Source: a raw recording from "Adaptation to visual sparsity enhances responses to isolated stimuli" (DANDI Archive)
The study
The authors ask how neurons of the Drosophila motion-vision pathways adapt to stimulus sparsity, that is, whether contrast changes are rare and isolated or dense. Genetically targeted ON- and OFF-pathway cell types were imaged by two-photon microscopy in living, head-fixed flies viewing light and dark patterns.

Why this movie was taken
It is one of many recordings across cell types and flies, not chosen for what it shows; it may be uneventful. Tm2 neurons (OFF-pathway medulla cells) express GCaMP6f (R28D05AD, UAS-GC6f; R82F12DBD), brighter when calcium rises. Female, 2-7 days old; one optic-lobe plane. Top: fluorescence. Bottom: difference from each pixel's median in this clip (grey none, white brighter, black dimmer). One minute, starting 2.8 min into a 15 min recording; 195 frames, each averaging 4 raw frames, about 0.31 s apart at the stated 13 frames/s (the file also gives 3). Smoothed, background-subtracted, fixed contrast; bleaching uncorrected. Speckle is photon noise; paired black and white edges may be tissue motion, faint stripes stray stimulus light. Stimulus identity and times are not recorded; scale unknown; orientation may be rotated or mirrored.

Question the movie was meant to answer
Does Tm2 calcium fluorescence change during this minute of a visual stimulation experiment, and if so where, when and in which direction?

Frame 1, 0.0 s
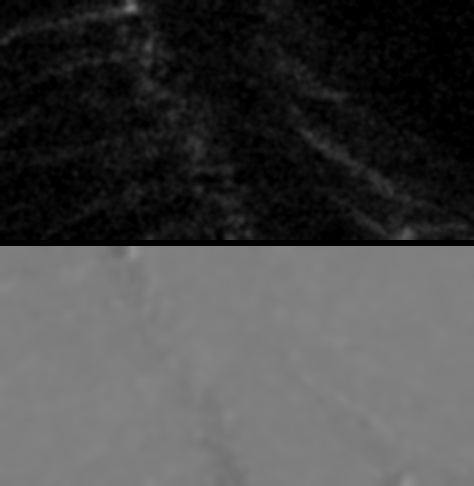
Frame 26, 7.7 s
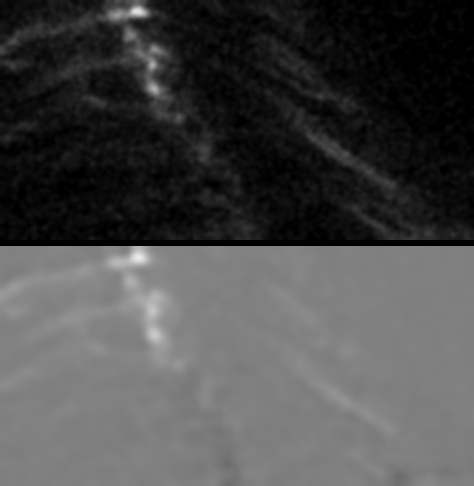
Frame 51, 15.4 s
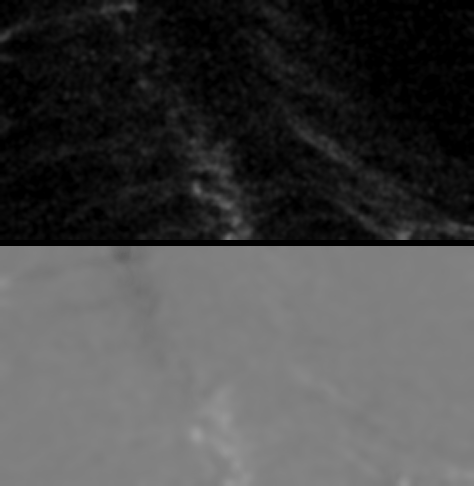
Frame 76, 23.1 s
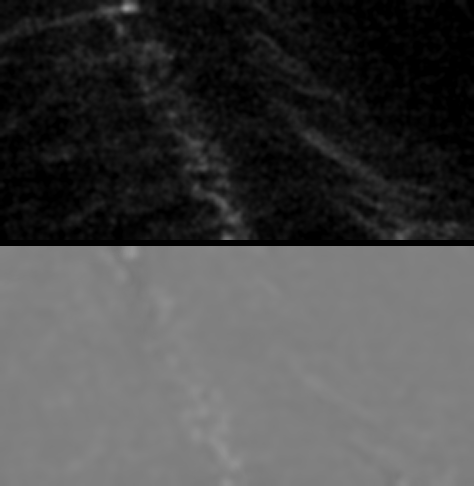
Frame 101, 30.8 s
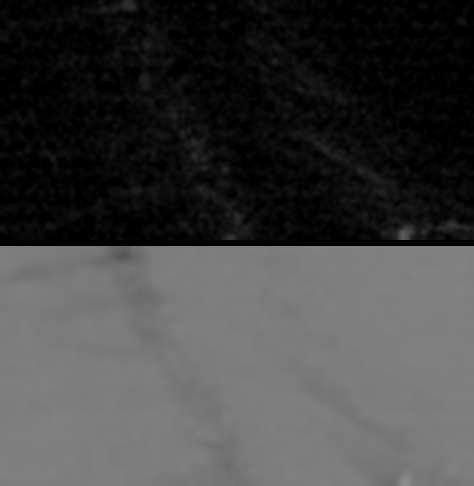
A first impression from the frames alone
Calcium repeatedly runs in one direction across neighbouring columns, with a similar short lag at very different intervals. Seen: the far end usually peaks one or two frames (0.3-0.6 s) after the first end, in both weak early events and strong late ones. The lag changes little whether runs come about 2 s apart (33-43 s) or 0.6-0.9 s apart (45.8-48.3 s). Inference: for a periodic pattern whose temporal frequency changed at fixed wavelength, the lag should scale with the interval. A similar lag with irregular intervals fits a scene of unevenly spaced dark features moving at constant velocity, so local feature density rather than speed would vary. Sampling at 0.31 s is coarse, so this is tentative.

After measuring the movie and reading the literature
Tm2 columns fire in order, 0.3 s apart
In one fly, 16 of 17 late activity peaks at one end of the imaged Tm2 band were followed about 0.3 seconds later by a peak at the other end, however far apart the events were, as if unevenly spaced features moved past the eye at a steady speed, although the stimulus was not recorded.

Three tests that would decide the cause cannot be run: a stimulus log, reversed or full-field stimuli in this fly, and frames at 13 Hz. One available test came out against a clean reading: by strict ordering over eight bins, only 3 of 12 late events run downward, none upward, 9 are unordered.

Tm2 cells form a retinotopic array, so a feature crossing the eye should light neighbouring columns in turn (established knowledge). After a quiet gap at 29-32.5 s, large events recur to the end. Delay from the top grows steadily along the band to 0.31 s. Sixteen of 17 top peaks are followed by a bottom peak exactly one frame later. Lag does not follow the interval before it, from 0.62 to 3.08 s (slope -0.002 +/- 0.014, n=15). In simulation a lag proportional to interval never produced this count; a constant one did in 16% of runs, and 20% speed jitter in 0.5%. Neurites beside the band agree. The rapid sequence at 45.8-48.3 s, central to the first reader's argument, is weaker: 3 of 4 peaks in order, one reversed.

For the first half the evidence is mixed. The ends correlate at one frame's lag (14 of 21 top peaks), and the neurites show a progressive delay. The middle of the band does not join. A run along the whole band is therefore not shown there.

The main rival is a fixed delay in the tissue under full-field flicker. In Tm2 fly 829, regular events that look like flashes reach most bins within about a frame, but the top-edge bin is late in 5 of 7, so local offsets exist. They run the other way and do not accumulate. Ordered events go in both directions in 3 of 5 other movies, none in Tm1 (0 of 10). I put the rival at 20%.

Could processing have made it? Averaging four frames cannot create a growing delay, but it forces lags towards whole frames and hides variation below roughly a tenth of a second (inference). Line scanning adds at most 0.077 s. The excerpt is one minute of 15, in one fly, with one direction.

The best reading is irregularly spaced features moving at near-constant velocity (about 70%). The order and timing are seen; motion, speed, spacing and darkness of the features are inferred. The nearest paper opened, PMC8371135, already models motion as passing an array of local filters, which entails delayed copies. What remains new is a measurement in one unlogged clip. The source paper could not be opened. The result mainly describes the stimulus, and is ordinary for the cells.

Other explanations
1. Fixed column-specific delay under full-field flicker: about 20%, raised after checking. For: it also gives an interval-independent lag; in fly 829 the regular, flash-like block shows the top bin late against bin 7 in 5 of 7 events (by 1-3 frames; r 0.66 at -1 frame), so local timing offsets do occur. That end-to-end offset is 0.17 s by fit. Against: there it is confined to the edge bin (bins 1-7 agree within about one frame), runs the opposite way, and does not grow smoothly. Low-pass slowing fits worse at the bottom (R2 0.50 v 0.69) but about equally in bins 1-3 (0.86 v 0.87, 0.76 v 0.78, 0.66 v 0.69).
2. Fixed-wavelength pattern of changing tempo: <3%. Slope and simulation oppose it.
3. Speed varying between events by 20% or more: about 5%. 16/17 is rare under it (0.5%), though the observed r is nearer to these simulations.
4. Line scan: <2%; at most 0.077 s, sign unknown (arithmetic).
5. Motion, bleaching, background subtraction: <2%.
6. Self-generated wave: about 3%; not excluded in this fly.

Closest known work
Nearest opened: PMC8371135 (passages read). Same: two-photon calcium imaging of Tm2 and other T5 inputs with bars and ternary stimuli, and a model in which a moving grating is processed by a hexagonal array of local filters, which entails delayed copies across columns. Differs: in the passages read, no cross-column lag per event against interval. What is left as new: only that measurement, in one unlogged clip; not a new principle.
Record of dandiset 001205 (opened). Same: the data, sparse v dense. Differs: abstract gives no lag.
PMC7069908 (opening only, not opened): motion extracted by comparing neighbouring units over time; a review.

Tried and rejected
- First event matching (nearest maximum in +/-3 frames) mixed neighbouring events: lags -3 to +6 frames; replaced.
- Withdrawn from my first draft: that early activity is only local synchronous patches (neurites show a progressive delay); that flash-like events in 829 show almost no end-to-end delay (0.17 s; edge bin late); that no runs in Tm1 had been tested per event (now 0 of 10 ordered).
- Self-repetition of the late pattern: only a modest bump at 6-7 frames (r up to 0.37).
- Sub-frame lags are drawn towards whole frames, so scatter of 0.25-0.37 s is not interpreted.
- The simulation's kernel and noise are my assumptions.

